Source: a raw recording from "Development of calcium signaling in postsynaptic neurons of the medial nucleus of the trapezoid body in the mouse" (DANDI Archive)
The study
The medial nucleus of the trapezoid body (MNTB) is an auditory brainstem relay of glycinergic neurons, each driven by a giant glutamatergic synapse, the calyx of Held. The authors image calcium in brainstem slices from mice aged one day to three weeks, spanning hearing onset at about day 12, while giving transmitter receptor agonists or trains of electrical stimuli, to ask how receptor-driven calcium signalling changes with age.

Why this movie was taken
It is one of many such recordings, not chosen for what it shows. AMPA, an agonist of AMPA-type glutamate receptors, was applied to a slice from a female mouse at postnatal day 7; time and dose are not stored. Widefield GCaMP fluorescence brightens as calcium rises. Left: fluorescence at one fixed contrast, not bleach-corrected. Right: dF/F against the first 40 s, smoothed and roughly bleach-corrected by region (black -6.3%, dark grey no change, white +19%). Motion is uncorrected: paired light and dark edges suggest movement, slowly darkening cells may be bleaching, and bands or uniform shifts may be optical. 100 frames, about 6 s apart, 0 to 595.1 s; every second raw frame, pixels binned 4x4. Scale not recorded; the picture may be rotated or mirrored.

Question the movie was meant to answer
Does calcium in MNTB neurons at this age change when AMPA is applied, and if so in which cells, when and for how long?

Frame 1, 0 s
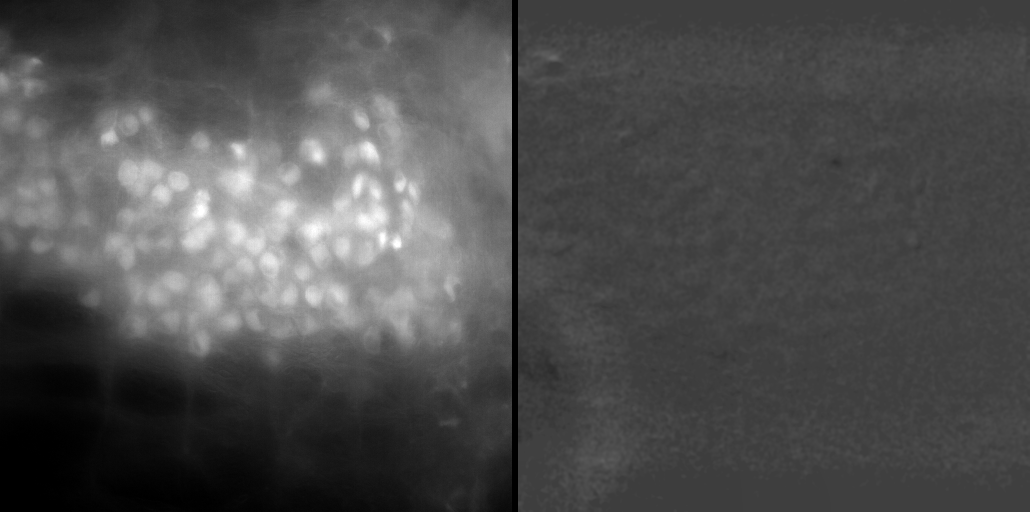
The MNTB neurons are at rest, before any visible response to AMPA. Their round GCaMP-filled somata pack into a band across the slice, with dimmer tissue around it that is probably fibre tracts and neighbouring brainstem. In the intact animal, each principal neuron is driven by one calyx of Held, whose glutamate opens postsynaptic AMPA receptors. The neuron then fires and releases glycine onto other auditory nuclei. At postnatal day 7, before hearing onset, calyces are known from other work to be in place but still maturing, and this circuit carries spontaneous activity from the cochlea, an input the slice has lost.

Bath AMPA would bypass the calyx and act on receptors directly. Calcium could enter through calcium-permeable AMPA receptors, through voltage-gated channels opened by depolarization, or through NMDA receptors relieved of magnesium block, and stores could amplify it. Pumps, exchangers and mitochondria would then clear it.

For now, dF/F is nearly flat across the nucleus and no soma stands out, so calcium is close to its baseline level. The somata differ in raw brightness, but that may reflect GCaMP expression, depth or health as much as resting calcium. The faint patch beyond the nucleus lies in dim tissue and is probably not cellular.

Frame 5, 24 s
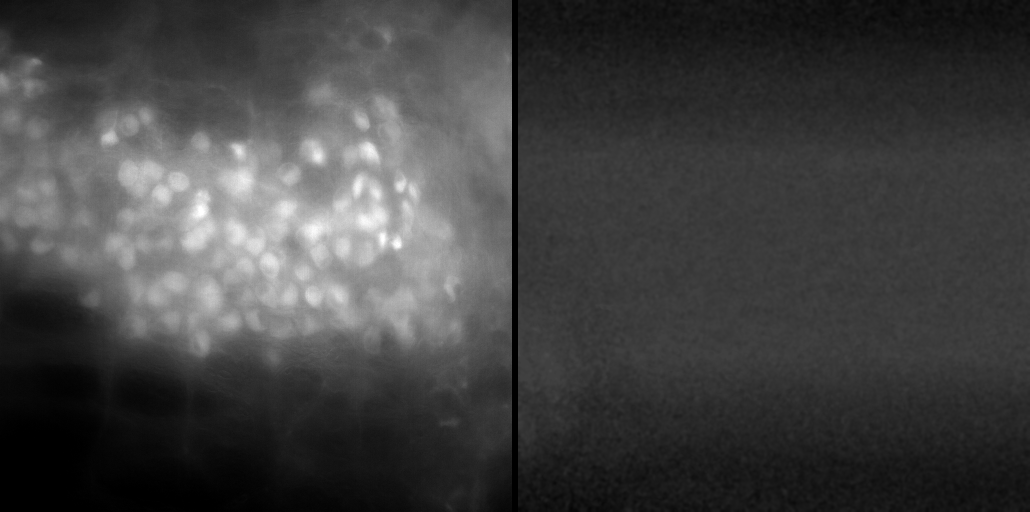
The MNTB neurons stay at rest over these 24 s: no soma brightens against its neighbours, in raw fluorescence or dF/F, so AMPA has either not reached the receptors or not yet raised calcium detectably. The darkening along both edges of the dF/F map runs straight across nucleus and surrounding tissue alike, ignoring cell outlines, so it is probably an illumination or camera effect rather than a fall in calcium.

The quiet also suggests that the neurons are not producing large, lasting calcium rises on their own. That would fit the loss of cochlear drive in a slice, although sparse firing could be too small for GCaMP to report, or fall between samples 6 s apart. Because these frames are part of the dF/F reference, a slow drift would be partly hidden, but a strong transient in one cell should still stand out. The faint patch beyond the nucleus has faded without involving any soma, which supports a non-cellular origin.

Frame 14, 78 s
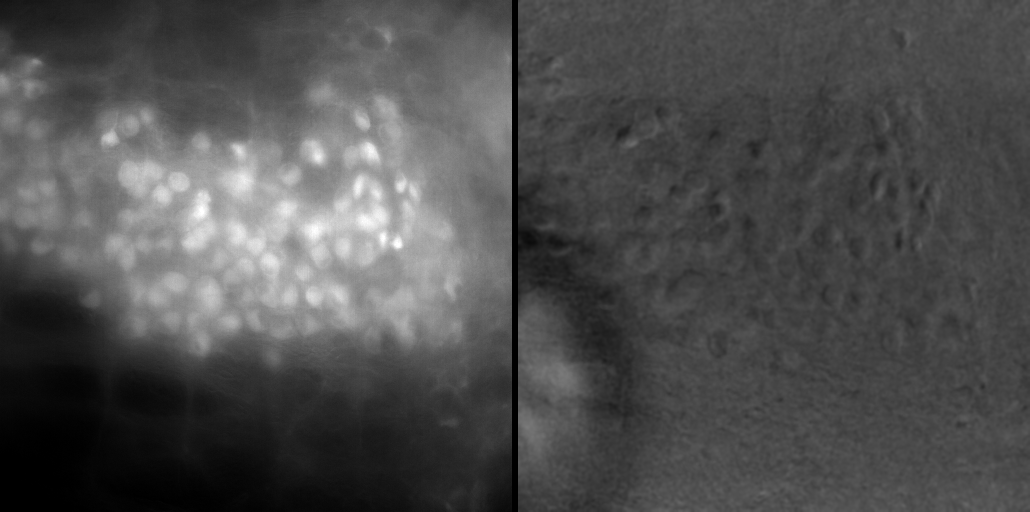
The MNTB neurons still show no calcium response to AMPA at 78 s: no soma fills with brighter GCaMP signal, so AMPA has probably not yet reached effective levels at their receptors. Instead, from about 42 s many somata gain paired light and dark edges that strengthen gradually, as expected if the slice is slowly shifting or changing focus. A few somata, mostly toward one margin of the nucleus, look slightly darker, which is more likely movement or bleaching than a fall in calcium.

The patch beyond the nucleus has returned and brightened since 36 s, so its earlier fading is weak evidence about its origin. It stays in dim tissue, ringed by a dark halo that reaches the nucleus's edge, and no response spreads from it through the somata. A local tissue or glial signal cannot be excluded, but stray light or tissue movement is likelier, since dF/F exaggerates small changes where baseline is low. The sudden lift of the outer tissue at 78 s follows straight bands and is probably optical.

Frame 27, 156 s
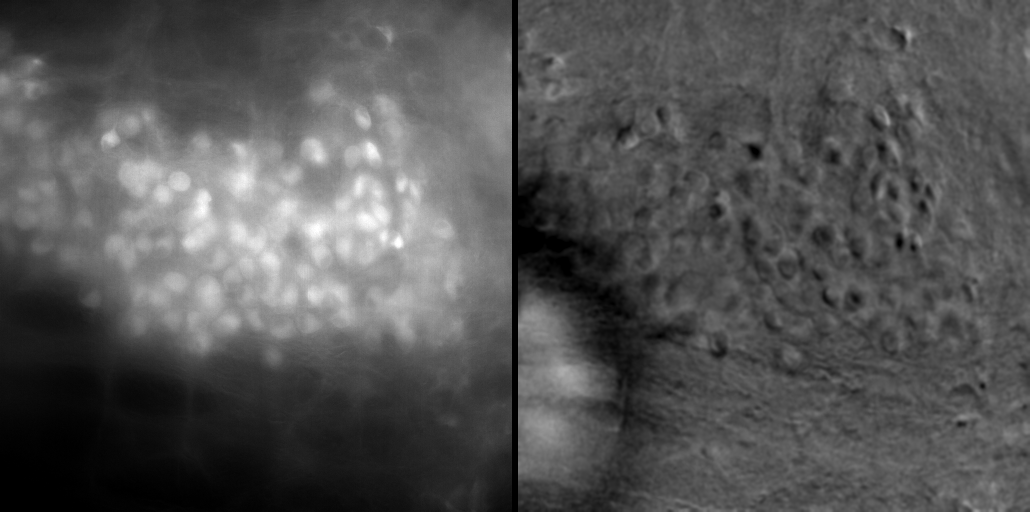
The MNTB neurons still show no convincing calcium response to AMPA by 156 s; what changed is the position of the tissue. At 120 s, for a single 6 s sample, the whole slice jumped: somata, surrounding fibres and thin strands outside the nucleus all gained paired light and dark edges together, which a calcium rise inside neurons would not produce. By 126 s the tissue had returned to within a small fraction of a soma's width of its old place. Somata look softer in raw fluorescence than at the start, but that softening has built up gradually throughout, as slow focus drift would do, and many show dark centres or rims in dF/F that barely change through 156 s.

A disturbance of the bath, perhaps a solution switch, could cause such a jolt, but the frames cannot show whether AMPA came with it. Swelling of depolarized neurons could also shift focus, though it would not explain the rapid return. A small calcium change could be hidden by this defocus; a strong rise across the nucleus should still show. The patch beyond the nucleus keeps brightening without recruiting somata, so it still says little about neuronal calcium.

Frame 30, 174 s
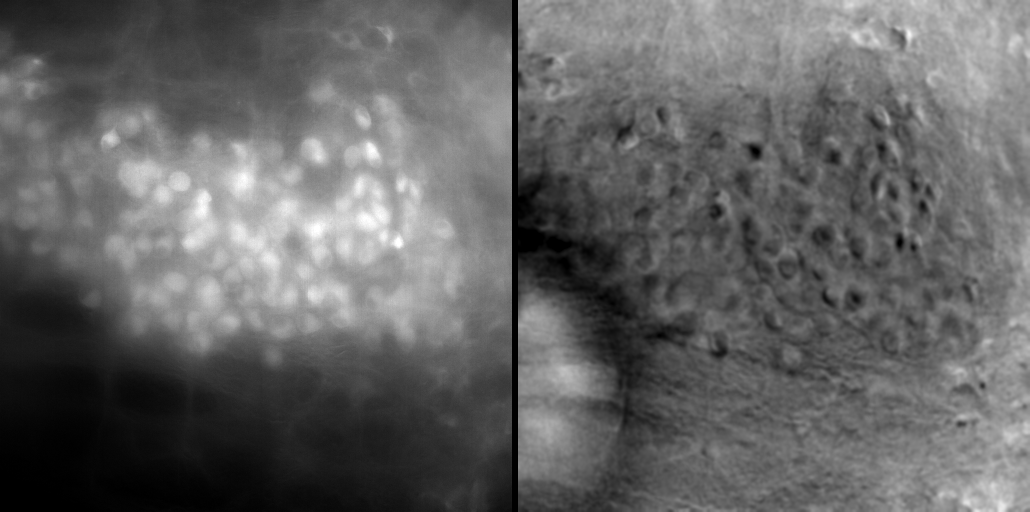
The tissue around the MNTB now raises its GCaMP signal while the MNTB somata lag behind, probably the first sign of AMPA acting on the slice. A small patch at the far margin of the surrounding tissue brightens by 162 s, dF/F starts to lift along two sides of the nucleus at 168 s, and by 174 s the rise is strong. It includes a few cell-sized outlines and thin processes that also become clearer in raw fluorescence, while the edges left by the earlier movement barely change. Calcium entry is therefore likelier than another jolt, although stray light may add to the diffuse part.

These responders could be neighbouring neurons, their dendrites or glia; the frames cannot tell. They may meet the drug earlier, or carry more AMPA receptors or calcium-permeable ones. Within the nucleus, no soma clearly fills with signal yet, and its brighter baseline would make an equal absolute rise look smaller in dF/F.

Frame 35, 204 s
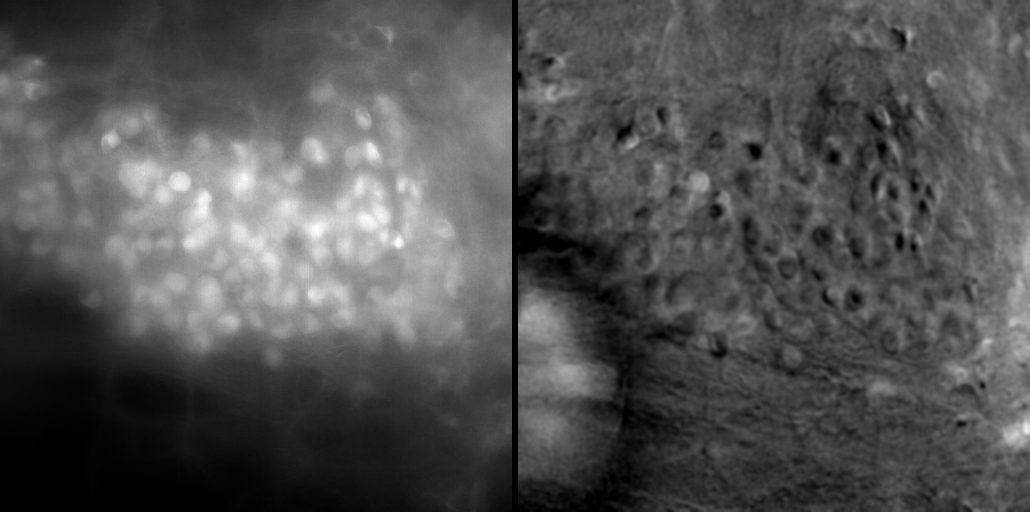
The first MNTB soma now clearly raises its calcium: a round cell body within the nucleus begins to brighten at 186 s, fills evenly by 192 s and stays bright through 204 s, in raw fluorescence as well as dF/F. It fills without the paired edges of movement, so this is probably real calcium entry, sustained for at least 12 s. Its packed neighbours hardly change, so either AMPA is still below an effective level for most cells or this neuron is unusually excitable, exposed or unhealthy; spontaneous activity is also possible.

Outside the nucleus, the rise seen at 174 s proves to be a transient. Tissue beyond the far end climbs from about 2% at 162 s to 9% at 186 to 192 s, then falls smoothly to about 7% by 204 s. Within it a cell-sized spot appears at 180 s and persists, and a cluster at the far margin peaks around 186 to 192 s and fades, as if its calcium were being cleared. A smooth rise and fall that includes cells fits a brief response to AMPA reaching the slice, in neighbouring neurons, their processes or glia; some glia elsewhere carry calcium-permeable AMPA receptors [PMC3063786]. The nucleus lifts by only about 2% over the same samples, without cell outlines, which could be weak calcium entry or scattered light. The sudden dimming at 204 s in straight bands along two edges of the tissue is a separate optical effect.

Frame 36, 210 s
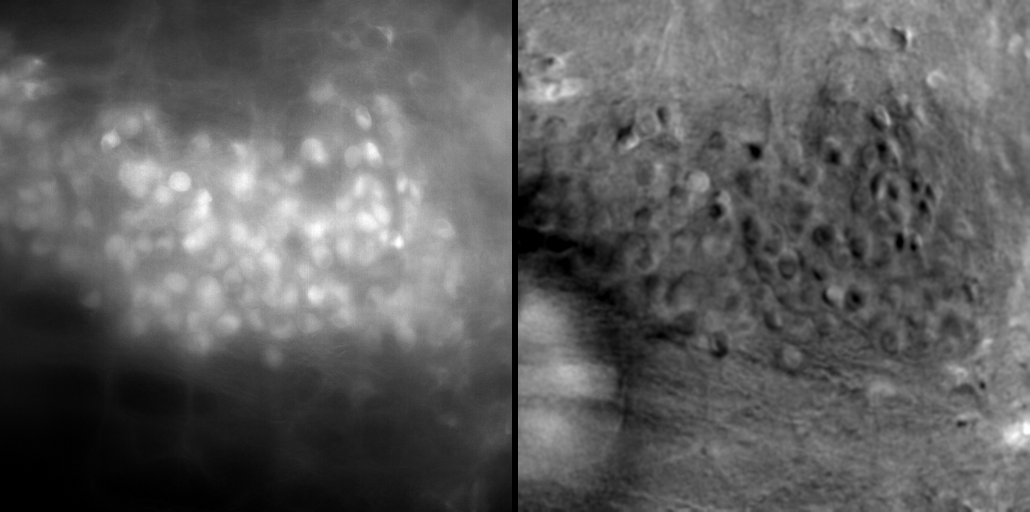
Two more MNTB neurons begin to raise their calcium at 210 s, while the first responder, now at least 18 s after it filled, is still high but stands out less from its neighbours. One of the new cells lies deeper at the same end; the other lies apart, nearer the middle of the nucleus, beside an old dark movement edge that has not changed. Both are only partly filled, so their size is uncertain, but each brightens locally without new displacement. A rise lasting this long in the first cell suggests continued entry or slow clearance rather than one brief burst of spikes, since GCaMP normally fades within seconds of a burst. Steady AMPA receptor drive would fit, but so would an unhealthy cell that clears calcium poorly. The remaining neurons stay unrecruited.

At the outer edge of the tissue, close to the end of the nucleus that holds the first responder, a cell cluster starts to brighten against its own surroundings, so calcium is probably rising there too. The broad lift of tissue on both sides of the nucleus within this one sample is a reversal of the 204 s dimming and is optical, whereas the tissue beyond the far end keeps declining smoothly from its earlier peak. A nucleus-wide AMPA response is still not visible.

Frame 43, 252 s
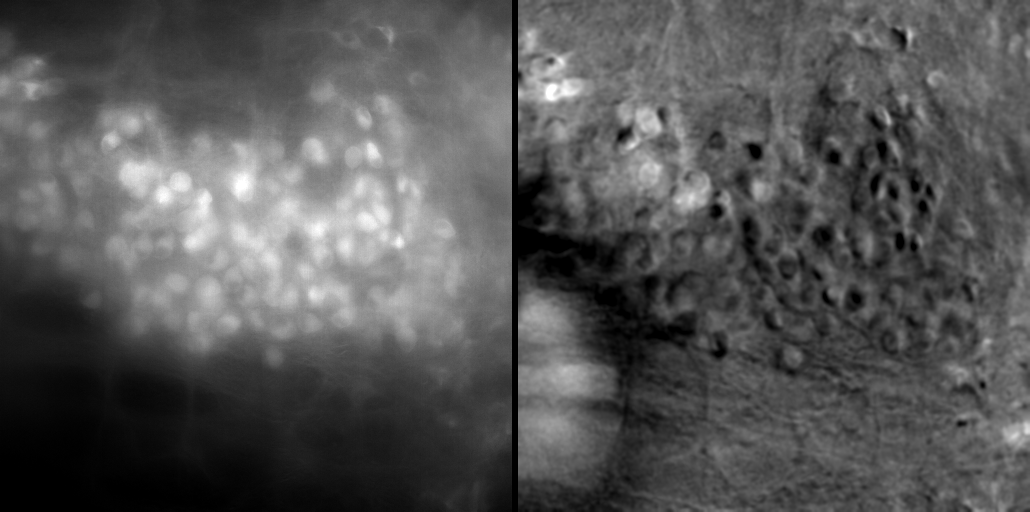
A group of MNTB neurons at one end of the nucleus now raises its calcium, the first response involving several neighbouring somata and probably AMPA's effect. The two cells that began at 210 s made real transients: both fill by 216 s and lose about half their rise by 240 to 252 s. Between 222 and 240 s, somata near the margin brighten, and by 252 s so have a direct neighbour of the first responder and another cell farther into the nucleus. One isolated soma in the far half also brightens by about 240 s. Several of these rises show in raw fluorescence too. The whole slice jolted again for one sample at 234 s and returned by 240 s, but several of these cells were rising before it and stay bright after it, so movement does not explain them.

The cells join one by one, and most of the nucleus stays unrecruited. AMPA arriving gradually from this side would fit for most of them, with each neuron responding at its own threshold, but the early cells in mid-nucleus and the far half do not lie on such a front. Local glutamate release or differences in cell health could also contribute. The cell cluster just beyond this end filled by 216 s and holds most of its rise, so calcium entry there is likely.

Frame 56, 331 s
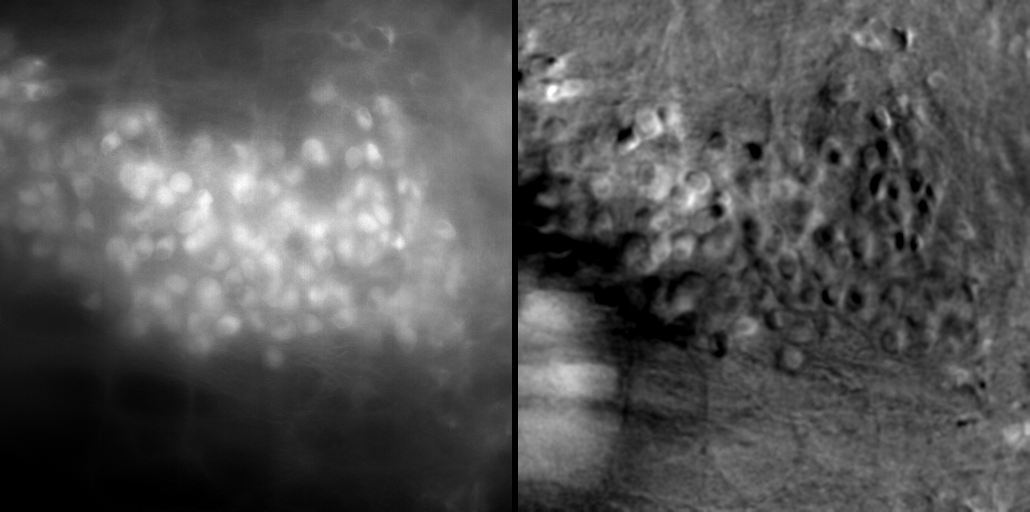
The calcium response spreads through this end of the MNTB and now reaches mid-nucleus, while its earlier members fade, so AMPA's probable effect is a staggered series of transients rather than one shared plateau. A soma deeper than the first group brightens by 277 s, two neighbours in the next row follow between 289 and 319 s, and another near the opposite margin appears by about 303 s. At mid-nucleus a soma rises sharply at about 277 s, and several others there brighten between about 252 and 313 s. Meanwhile the responder farther into the nucleus has faded by about 295 s, and the deeper of the two 210 s cells is back near its starting level. The first responder no longer stands out much, partly because its surroundings have risen. One early marginal cell now has a dark centre, although focus drift could also hollow it out.

Most rises last about a minute or less at half their height. Slow drug penetration and different thresholds still fit the order. Decline while others rise could reflect clearance, receptor desensitization or inactivation of calcium channels. A hazy lift between somata accompanies the spread, perhaps from dendrites or deeper cells, while nearly all somata at the far end remain unrecruited. The darkening margin ignores cell outlines and is probably optical.

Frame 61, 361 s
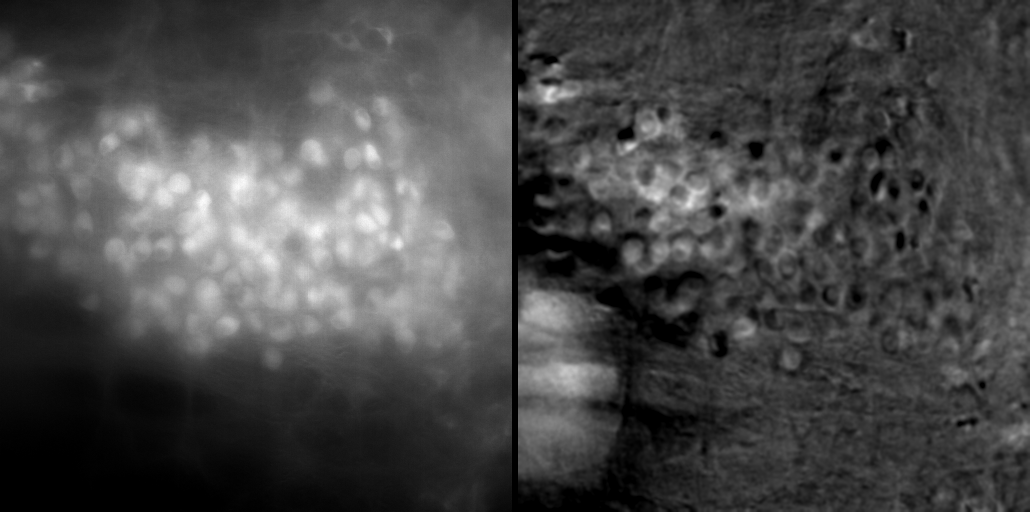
The calcium response keeps spreading slowly through the responding end of the MNTB, with no nucleus-wide surge. In the deeper row that had begun to respond, another soma brightens from about 343 s and is well filled by 361 s, beside neighbours that are declining but still raised. A small cell nearer the nucleus's end also stands out by 349 s. Mid-nucleus, the haze persists between somata whose centres stay darker, so calcium may be raised in dendrites, out-of-focus cells or thin perinuclear cytoplasm. Continued AMPA drive reaching more cells would fit. The earliest responders have lost most of their contrast with neighbouring tissue, so in these cells clearance has outrun entry even as others are recruited.

The last step, from 355 to 361 s, needs caution: the whole slice jolts for the third time, moving back part of the way toward its starting position, while the surrounding tissue dims in straight bands. The softened dark edges on far-end somata follow from that move, so far-end recruitment remains unproven.

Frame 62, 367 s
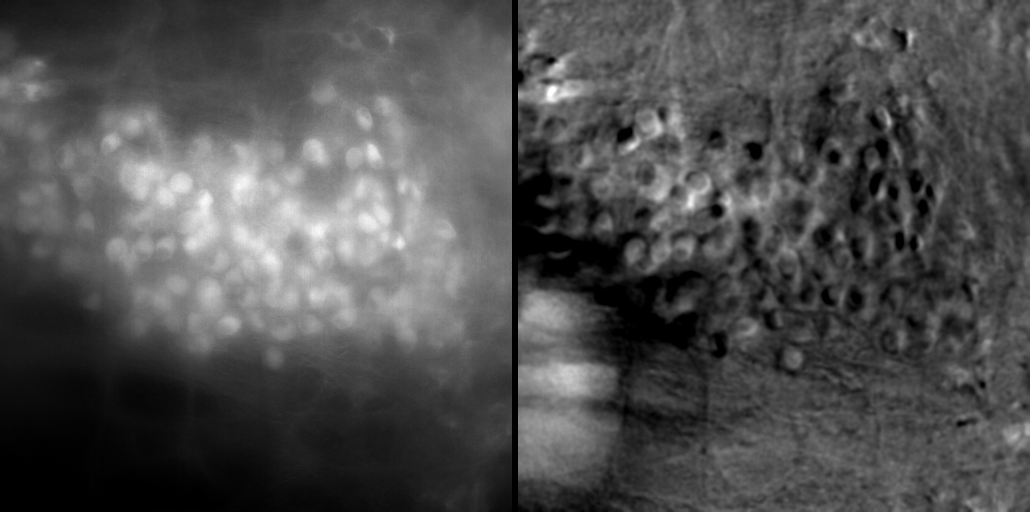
The responding end of the MNTB holds the calcium it had already gained, with no clear new recruitment in this 6 s step. The somata of the deeper row, including the one that filled by 361 s, stay brighter than the tissue around them, which fits continued entry under AMPA, or slow clearance. Their signal is more crescent-shaped, and dark edges sharpen again on somata across the nucleus, including the far end, because the slice has slipped back to where it sat before the 361 s jolt. That is tissue movement, not calcium redistributing inside each neuron.

Allowing for the movement, the haze between mid-nuclear somata is as strong as before, so it is more likely signal in processes or out-of-focus cells than a product of the jolt. The tissue outside the nucleus lifts again in straight bands, which is optical. The far end still shows no clear response.

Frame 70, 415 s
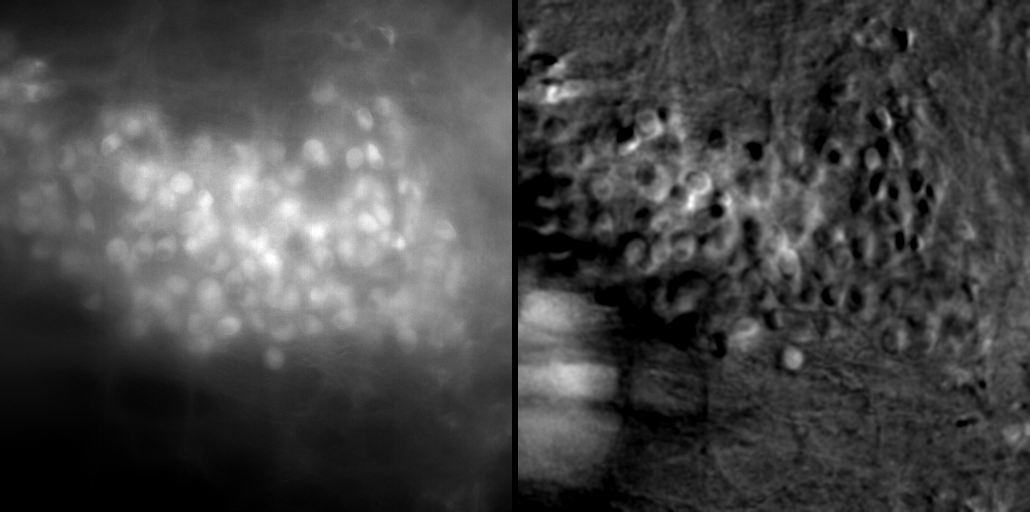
The calcium response strengthens at mid-nucleus and appears in a lone cell just outside the MNTB margin, continuing the cell-by-cell recruitment. A mid-nuclear soma begins to brighten by 373 s and is strongly raised by 385 s, together with a branching strand beside it, possibly its dendrite or a neighbour's process. The lone cell, only modestly raised at 367 s, also fills evenly by 385 s. A neighbouring mid-nuclear soma rises with them, another follows at about 403 s, and one soma near the margin in the far half fills modestly by 385 s and is already fading. Movement edges nearby hardly change, so calcium entry is the best reading.

The two brightest cells peak at about 391 to 397 s and by 415 s have lost roughly a quarter of their rise, so clearance is already outpacing entry in both. Such slow decline fits continued but weakening AMPA drive, or slow clearance of one load. These cells lie apart, with quiet neurons between them, so differences in sensitivity or drug access probably matter as much as a smooth advancing front. The haze between mid-nuclear somata persists, and except for that one soma the far end shows no clear recruitment. The surrounding tissue's repeated lifting and dimming in bands is optical.

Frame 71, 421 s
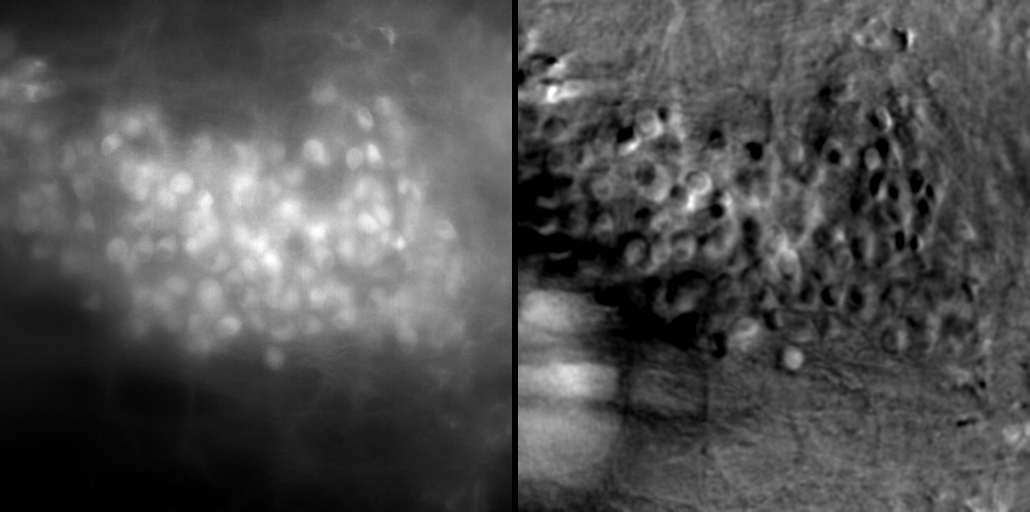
The recently recruited MNTB neurons continue to lose calcium slowly, and no new soma joins in this 6 s step. The mid-nuclear soma and the strand beside it are still raised, as is the lone cell outside the margin, but both cells have slipped a little further below their peaks of about 391 to 397 s. Clearance therefore runs slightly ahead of entry, as it would if AMPA drive were weakening through desensitization or calcium-channel inactivation, although slow clearance of one load would look similar. The lone cell has a dark crescent along one side, so slight displacement may add to its contrast, but its even filling still favours a real rise.

The tissue outside the nucleus lifts on both sides within one sample, while the bright nucleus and the movement edges on its somata barely change. This repeats the earlier on-and-off lifts and is probably optical, not AMPA reaching new cells. Most far-end somata remain unrecruited.

